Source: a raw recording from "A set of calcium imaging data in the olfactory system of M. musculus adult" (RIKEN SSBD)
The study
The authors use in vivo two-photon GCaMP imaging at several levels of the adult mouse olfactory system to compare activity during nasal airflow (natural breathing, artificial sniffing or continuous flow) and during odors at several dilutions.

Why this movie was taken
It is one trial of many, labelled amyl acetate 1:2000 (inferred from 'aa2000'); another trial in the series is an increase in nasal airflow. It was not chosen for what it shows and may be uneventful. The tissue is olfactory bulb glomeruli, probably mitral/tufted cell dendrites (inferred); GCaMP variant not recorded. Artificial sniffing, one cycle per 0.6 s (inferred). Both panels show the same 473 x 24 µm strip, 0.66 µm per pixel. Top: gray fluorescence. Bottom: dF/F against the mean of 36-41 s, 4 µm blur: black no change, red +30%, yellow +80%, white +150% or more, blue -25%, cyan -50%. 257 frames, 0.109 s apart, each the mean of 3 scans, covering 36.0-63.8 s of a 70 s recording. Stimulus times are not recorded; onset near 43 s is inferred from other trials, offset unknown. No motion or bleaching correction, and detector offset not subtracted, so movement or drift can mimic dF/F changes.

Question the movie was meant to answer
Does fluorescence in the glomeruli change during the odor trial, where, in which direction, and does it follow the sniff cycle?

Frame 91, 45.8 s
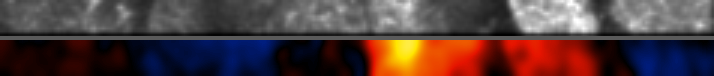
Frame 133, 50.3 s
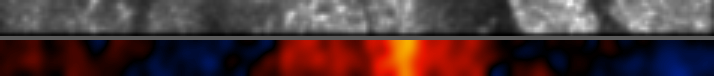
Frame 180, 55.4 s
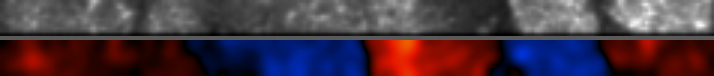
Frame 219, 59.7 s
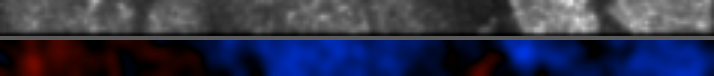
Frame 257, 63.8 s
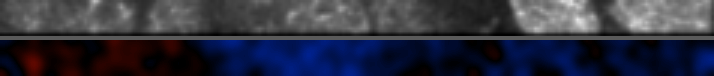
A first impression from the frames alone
Two separated transient responders become depressed together before the sustained responder has switched off. Frames: at 55.4 s the central and second-from-right glomeruli are both clearly below their means, while the glomerulus just right of centre, lying between them, is still strongly raised. By 55.8-56.6 s both are deeper, bounded by their own borders, and the middle one has only returned to about its mean. Both had responded only early to odor. Inference: the depression begins around odor offset but is not simply a consequence of the main responder going silent. Candidates are inhibition recruited during odor, reduced receptor release, or a drop in nasal flow at valve switching acting on airflow-sensitive glomeruli. Against a pure flow drop, the airflow-sensitive dim neuropil left of centre does not sink with them. A similar late decline noted in the companion airflow trial means it may not be specific to odor.

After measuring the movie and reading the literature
Glomeruli dip below rest when odor ends
In one odor trial, two separate odor-input units in a mouse's olfactory bulb dropped below their resting signal for seconds, in the same sniff as the strongly responding unit between them switched off; the cause was not tested, but units that had just been excited were the ones that dipped.

What could not be tested comes first: there is one odor trial, no blank or repeat, no flow record, no receptor imaging and no inhibitor, so the mechanism is inferred.

Amyl acetate excites three neighboring glomeruli. The central one (D) and the second from the right (F) respond strongly at onset, then weakly (D) or not at all (F); the one between them (E) stays excited in step with the sniffs. The first reader suspected that D and F become depressed before E switches off.

The depression is seen in 2 of 2 named glomeruli. At 56-58 s D is at -23.2% and F at -23.6%, outside all their pre-stimulus 2-s means. With a later baseline D's dip shrinks to -18.2% but remains. E also ends slightly low (-6.3%).

The order is not supported. D and E share their last sniff peak, at 55.11 s. A third of a second later E is at +37%, within the +19 to +54% reached at that delay after its 13 earlier peaks; D is below all of its own. Half-falls lie about one frame apart. Still frames caught E in its ordinary decay. Averaging 3 scans blurs timing to about 0.1 s but cannot create dips lasting seconds; movement is small.

Across 7 glomeruli and two trials (odor and airflow), all 8 of 8 cases driven at onset end below baseline, against 1 of 6 undriven. Within glomeruli, the larger onset goes with the lower after-level in 6 of 7. B and C dip after airflow, which excited them, but not after odor, which did not; this argues against a fall in nasal flow as sole cause.

I favor an after-effect of a glomerulus's own excitation, such as adaptation, at about 45%. Several results weaken it. Among driven cases depth does not scale with onset (rho -0.17). Resting sniff amplitude, which might explain E's small dip, gives only p 0.14. A, excited late in the odor, does not dip. F fails the paired test, does not recover, and its dip after airflow is within spontaneous range, so the airflow trial clearly repeats the effect only in D. After airflow D's mean recovers but its sniff modulation does not. Rises in B after odor and A after airflow leave targeted inhibition plausible (about 30%).

The nearest opened paper, PMC4585128, attributes reduced responses after long odor to receptor-neuron adaptation. M/T suppression with reduced glutamate input (PMC8059884) and M/T decrement responses (PMC6397952) are also known. What is left as new is the seconds-long below-rest dip, in few glomeruli. The probable source paper was not accessible and may plot it. This is a modest new case of a known kind.

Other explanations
1. Lateral, intraglomerular or feedback inhibition recruited during stimulation and outlasting it (about 30%). For: B and C sit slightly low during odor and B rises to +14% after it; A rises to +18% after airflow, so opposite-signed offset changes exist; lack of grading with own excitation. Against: undriven glomeruli are not depressed (0-1 of 6), so it would have to be targeted at driven ones. Needs GABA block: not testable.
2. Fall in nasal flow at valve switching (about 7%). Against: end of airflow stimulus lowers B and C (-6.7, -9.9% at 56-58 s), whereas after odor they are at +14.0 and +0.1%, and C's rhythm continues. Needs a flow record: not testable. A smaller flow contribution is possible.
3. Spontaneous or state fluctuation (about 5% for D; about 30% as a contributor in F, whose airflow-trial dip is within its spontaneous range).
4. Indicator nonlinearity or calcium-extrusion undershoot (about 8%). For: dip only in excited cases. Against: E, most activated, dips little.
5. Movement, focus, bleaching, display, averaging (about 3%). Shifts at most 0.34 displayed px, texture correlation 0.92-0.98 in D and F.
6. Receptor-level inhibition by odor (about 2%): D's airflow-trial dip argues against it as sole cause.

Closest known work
NEAREST OPENED: PMC4585128 (passages): mouse glomeruli, GCaMP2; after 30 s odor, odor-evoked responses fall while nerve-shock responses show little habituation, attributed to receptor-neuron adaptation. Same: reduced glomerular response after prolonged odor. Differs: test responses, not a below-rest dip of ongoing sniff activity. LEFT AS NEW HERE: only a seconds-long below-rest offset dip in driven glomeruli, in one odor trial (2 clear, 1 slight) and, more weakly, one airflow trial.
PMC8059884 (passages): M/T suppression nearly always accompanied by suppressed glutamate input. Same: glomerular suppression and candidate causes. Differs: window ends 0.5 s after odor offset.
PMC6397952 (passages): M/T cells decreasing firing on downward concentration steps, history dependent. Differs: spikes, step to lower odor.
PMC13116878 (passages): basal glomerular activity partly airflow-driven. Differs: no offset dip in passages read.
PMC3578271 (passages): ON, OFF and inhibited responses, including isoamyl acetate. Differs: OFF is a rise (compare B).
PMC3610170 (passages): sniff-locked M/T signals habituate during odor. Differs: no offset dip in passages read.
Search abstracts only, not opened: PMC6367436, PMC4801895, PMC3166066.

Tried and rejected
- D and F dipping before E switches off: rejected; E at that moment is within its ordinary within-sniff range and half-falls differ by about a frame.
- Dip graded by size of own excitation: tested and not found among driven cases. Floor idea for E: direction fits, p 0.14, not established.
- Flow drop as sole cause: rejected on B and C.
- Motion/focus: small shifts, stable texture; first attempt crashed.
- Projection/averaging: each frame averages 3 scans, which limits timing to about 0.1 s but cannot create seconds-long dips. The display's blur and dF/F were bypassed, except that the gray panel is lightly smoothed. The reader's selected stills did create the apparent lead, by catching E mid-decay. Choice of baseline changes D's depth (-23 to -18%), not its sign. Unsubtracted detector offset could alter percentages, not sign.
- Deconvolution (assumed tau 0.4 s) used only as a visual check.
- Airflow recovery fit failed (8.9 +/- 18.6 s).
- Two searches refused, quota spent.

